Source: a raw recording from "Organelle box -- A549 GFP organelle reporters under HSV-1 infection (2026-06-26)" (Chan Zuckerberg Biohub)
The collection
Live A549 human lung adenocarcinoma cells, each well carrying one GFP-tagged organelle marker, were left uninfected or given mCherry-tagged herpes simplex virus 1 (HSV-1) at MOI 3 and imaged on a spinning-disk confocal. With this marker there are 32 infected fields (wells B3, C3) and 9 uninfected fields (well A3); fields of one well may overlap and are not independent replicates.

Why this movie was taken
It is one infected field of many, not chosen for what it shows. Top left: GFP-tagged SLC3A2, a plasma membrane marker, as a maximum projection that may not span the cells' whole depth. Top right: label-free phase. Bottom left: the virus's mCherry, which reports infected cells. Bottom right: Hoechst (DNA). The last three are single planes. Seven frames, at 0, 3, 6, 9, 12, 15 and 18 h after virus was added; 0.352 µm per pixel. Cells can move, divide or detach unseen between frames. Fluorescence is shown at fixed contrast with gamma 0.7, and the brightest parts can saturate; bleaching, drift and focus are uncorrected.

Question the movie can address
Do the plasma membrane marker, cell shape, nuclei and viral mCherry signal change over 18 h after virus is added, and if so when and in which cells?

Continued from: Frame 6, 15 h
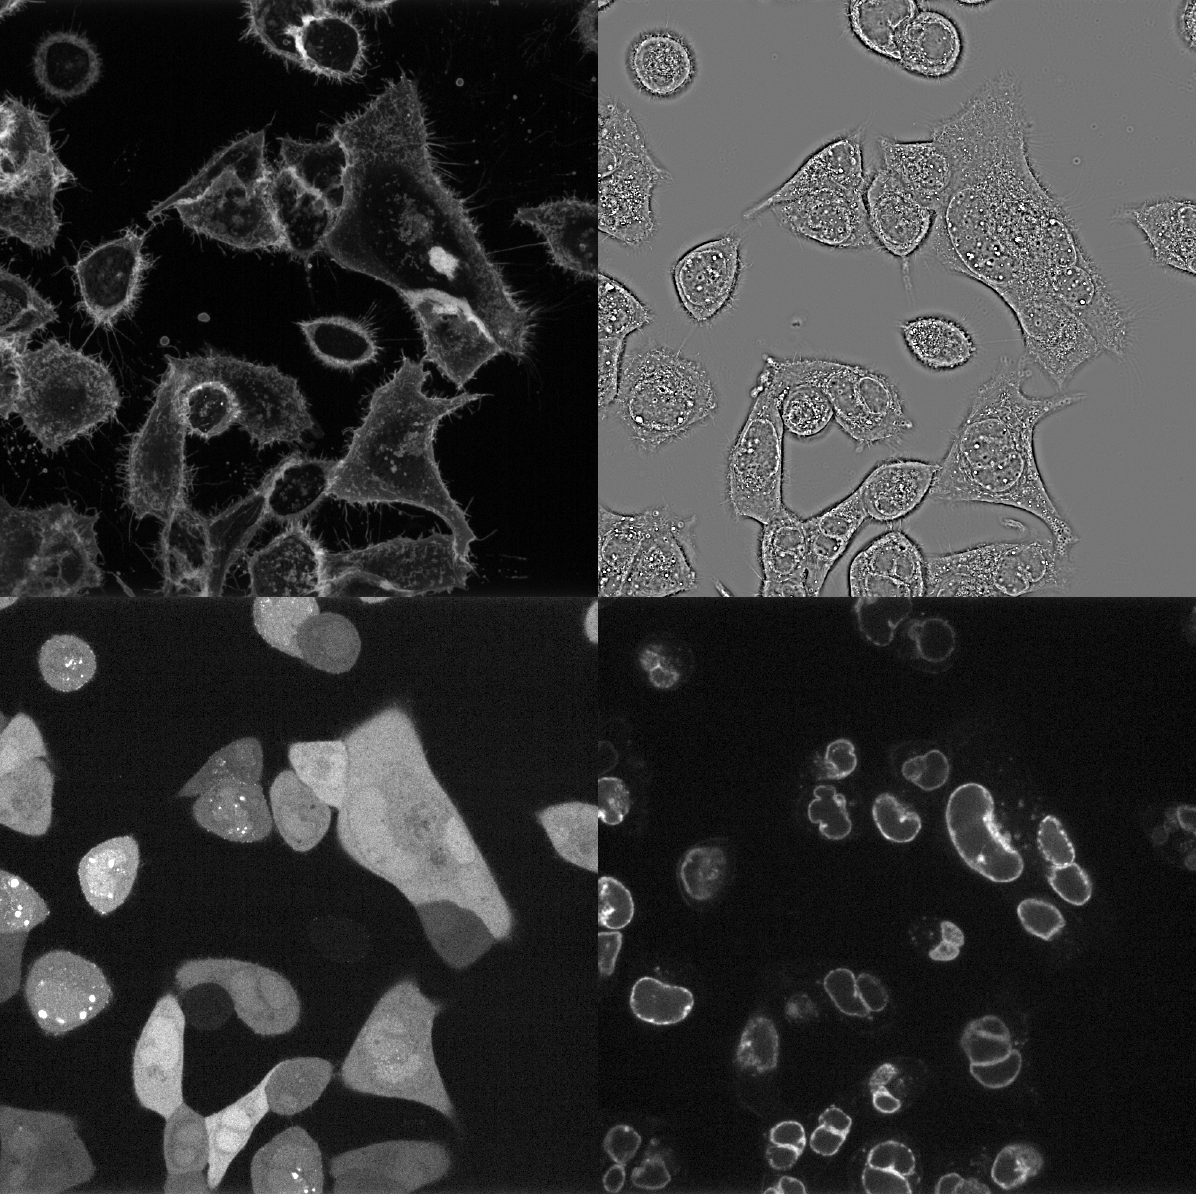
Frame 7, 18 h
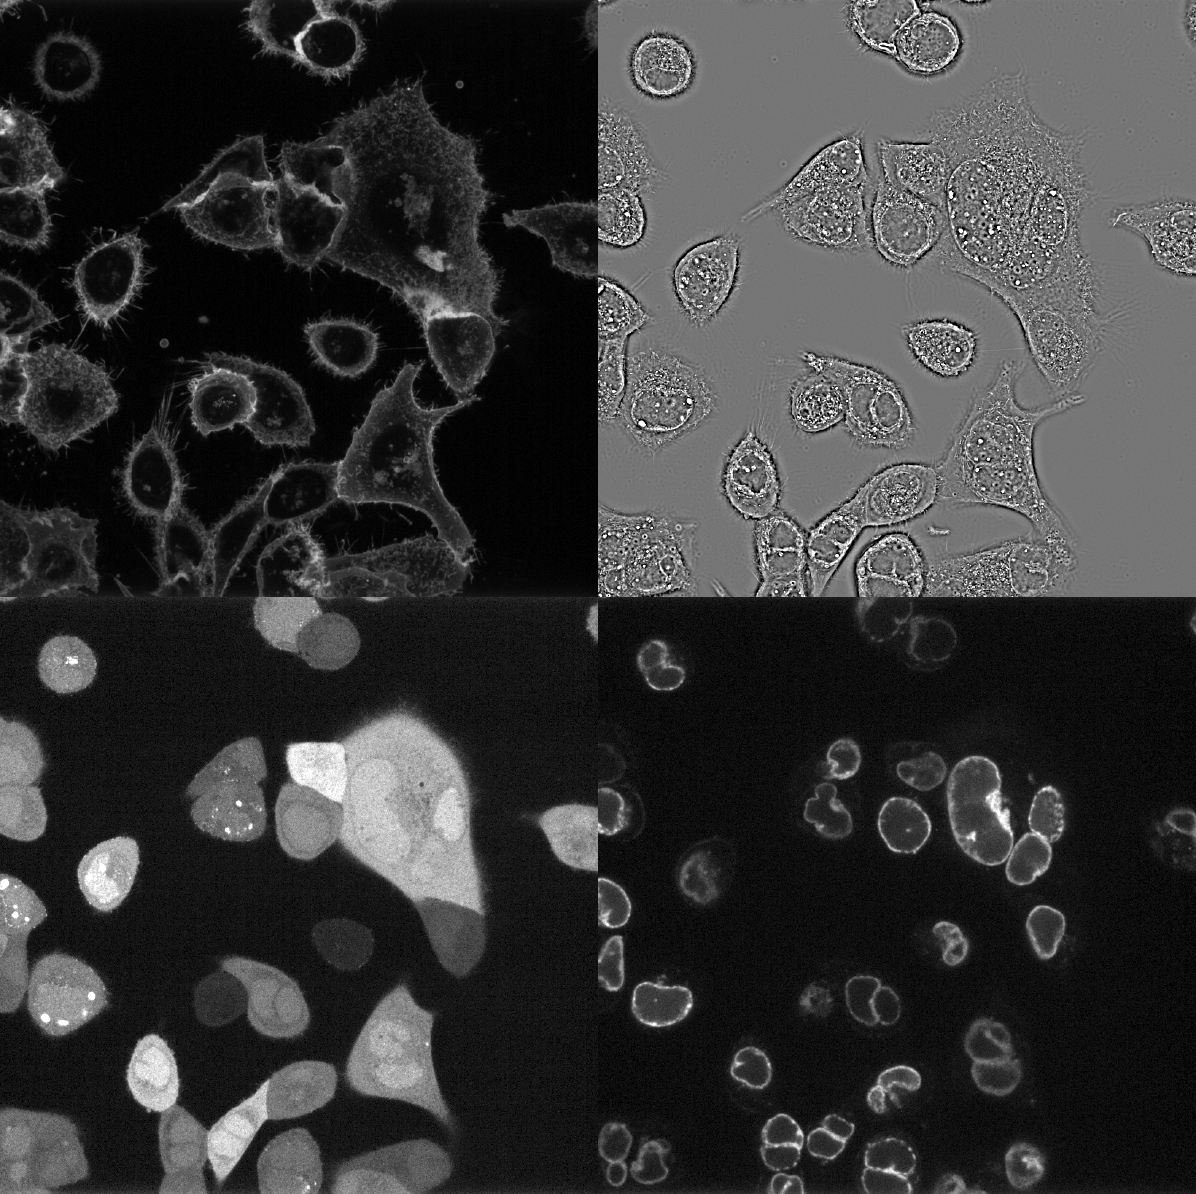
Between 15 and 18 h infected cells diverge: viral reporter climbs further in some and has levelled off in others, while spreading gives way to renewed contraction and SLC3A2-covered area falls back to roughly its 9 to 12 h level. The rightmost upper-island cell becomes one of the brightest, whereas the first-positive upper-edge cell has held a plateau since 9 h. mCherry remains higher over most nuclei than over cytoplasm, clearly so in the giant cell and the bilobed re-spread cell, but the typical excess of about a third is no greater than at 15 h. Nuclear import or retention of a tagged viral protein probably explains it.

The small spindle cell, last to show reporter, brightens further, and dark gaps now open in chromatin that had been filled since 6 h. Even this late starter therefore follows the sequence of expression and chromatin displacement, consistent with growing replication compartments. The upper-island cell that had retracted widens again, and its notched nucleus returns to the round, thin-rimmed outline it had at 12 h, so that notch was a transient change of shape or focal plane.

The bright elongated cell below the blebbed body shortens into a spiky oval with a hollow nucleus, and the arched cell beside that body compacts, while the giant cell broadens. Its internal SLC3A2 cluster becomes dimmer and less compact, perhaps as membranes disperse.

The giant cell's dim lower neighbour has a rimmed nucleus despite weak mCherry, so reporter level predicts chromatin remodelling only loosely. Most cells still keep SLC3A2-lined borders and retain mCherry, arguing against widespread lysis by 18 h.

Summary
SLC3A2 partners amino acid transporters and integrins at the cell surface; here it outlines A549 cells as HSV-1 takes over their nuclei. At 0 h most cells are spread, with no detectable mCherry, though one giant cell and a blebbed body are already abnormal. By 3 h many cells detach from neighbours and round up, leaving SLC3A2-positive spikes, while mCherry is clear in only one. By 6 h contraction is widespread, viral expression is scattered, and the giant cell has probably fused with two neighbours: three bordered, mononucleate cells become one cell that later shows three nuclei. By 9 h most cells are positive at differing levels, and some begin re-spreading; more follow at 12–15 h, as the last clearly negative spindle cell becomes faintly positive. Many nuclei become hollow with thin DNA rims, consistent with replication compartments pushing chromatin outward. mCherry is higher over nuclei in the two best-measured cells at 6 h and in most by 12 h, probably through import or retention of a tagged viral protein. By 18 h contraction resumes in several cells, and the spindle cell's chromatin begins to hollow. Most cells keep SLC3A2-lined borders, and I saw no widespread lysis.

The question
Largely answered for this field. All four features change. Shape changes first (0 to 3 h), before detectable reporter in most cells: SLC3A2-covered area drops from about three quarters of the field to about half by 6 h, recovers slightly by 15 h and falls again by 18 h. mCherry is scattered at 6 h and general at 9 h. Distinctly hollow nuclei rise from none at 0 h to about half at 9 h and about 60% from 12 h; the late, dim spindle cell keeps fuller chromatin until 15 h, but reporter level predicts rimming only loosely. SLC3A2 persists at the surface; its dark centres track cell thickness, so loss is not shown. Three uninfected fields show no mCherry, essentially no hollow nuclei and no general rounding; their cells divide and spread until they cover nearly the whole field. Two other infected fields, one from the second well, repeat the contraction and hollowing, but without a sustained recovery of covered area. Inoculation with virus is therefore the likely cause of both changes, but the controls come from one well and fields within a well are not independent. Blurred Hoechst at 0 h and uncertain tracking limit chromatin timing in single cells.

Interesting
1. The giant cell probably fused with two neighbours between 3 and 6 h, early relative to visible reporter. Its SLC3A2 spots then gather into one cluster among the nuclei (6 to 9 h), compact at 15 h and looser at 18 h. Viral glycoproteins on cell surfaces or from incoming virus could fuse cells, and pooled Golgi or endosomal membrane could form the cluster. Fairly confident of fusion, though it fell between frames; the cluster's cause is uncertain. Test with minute-scale imaging of mixed cells carrying two cytoplasmic labels, plus Golgi and endosome markers.

2. Early onset does not predict final reporter level: an upper-island cell, dim at 9 h, outshines the first-positive upper-edge cell at 18 h, which plateaus from 9 h. Cell state may set output independently of entry time. Moderately sure, since thickness, focal plane and saturation affect brightness. Test with volumetric imaging and viral genome counts per cell.

3. The blebbed body, lobed at 6 h, becomes a smoother, round, SLC3A2-rimmed cell by 15–18 h, with weak mCherry and faint DNA. It may have survived blebbing, but replacement by another cell between frames is possible. Low confidence. Test with minute-scale imaging plus caspase and membrane-integrity reporters.

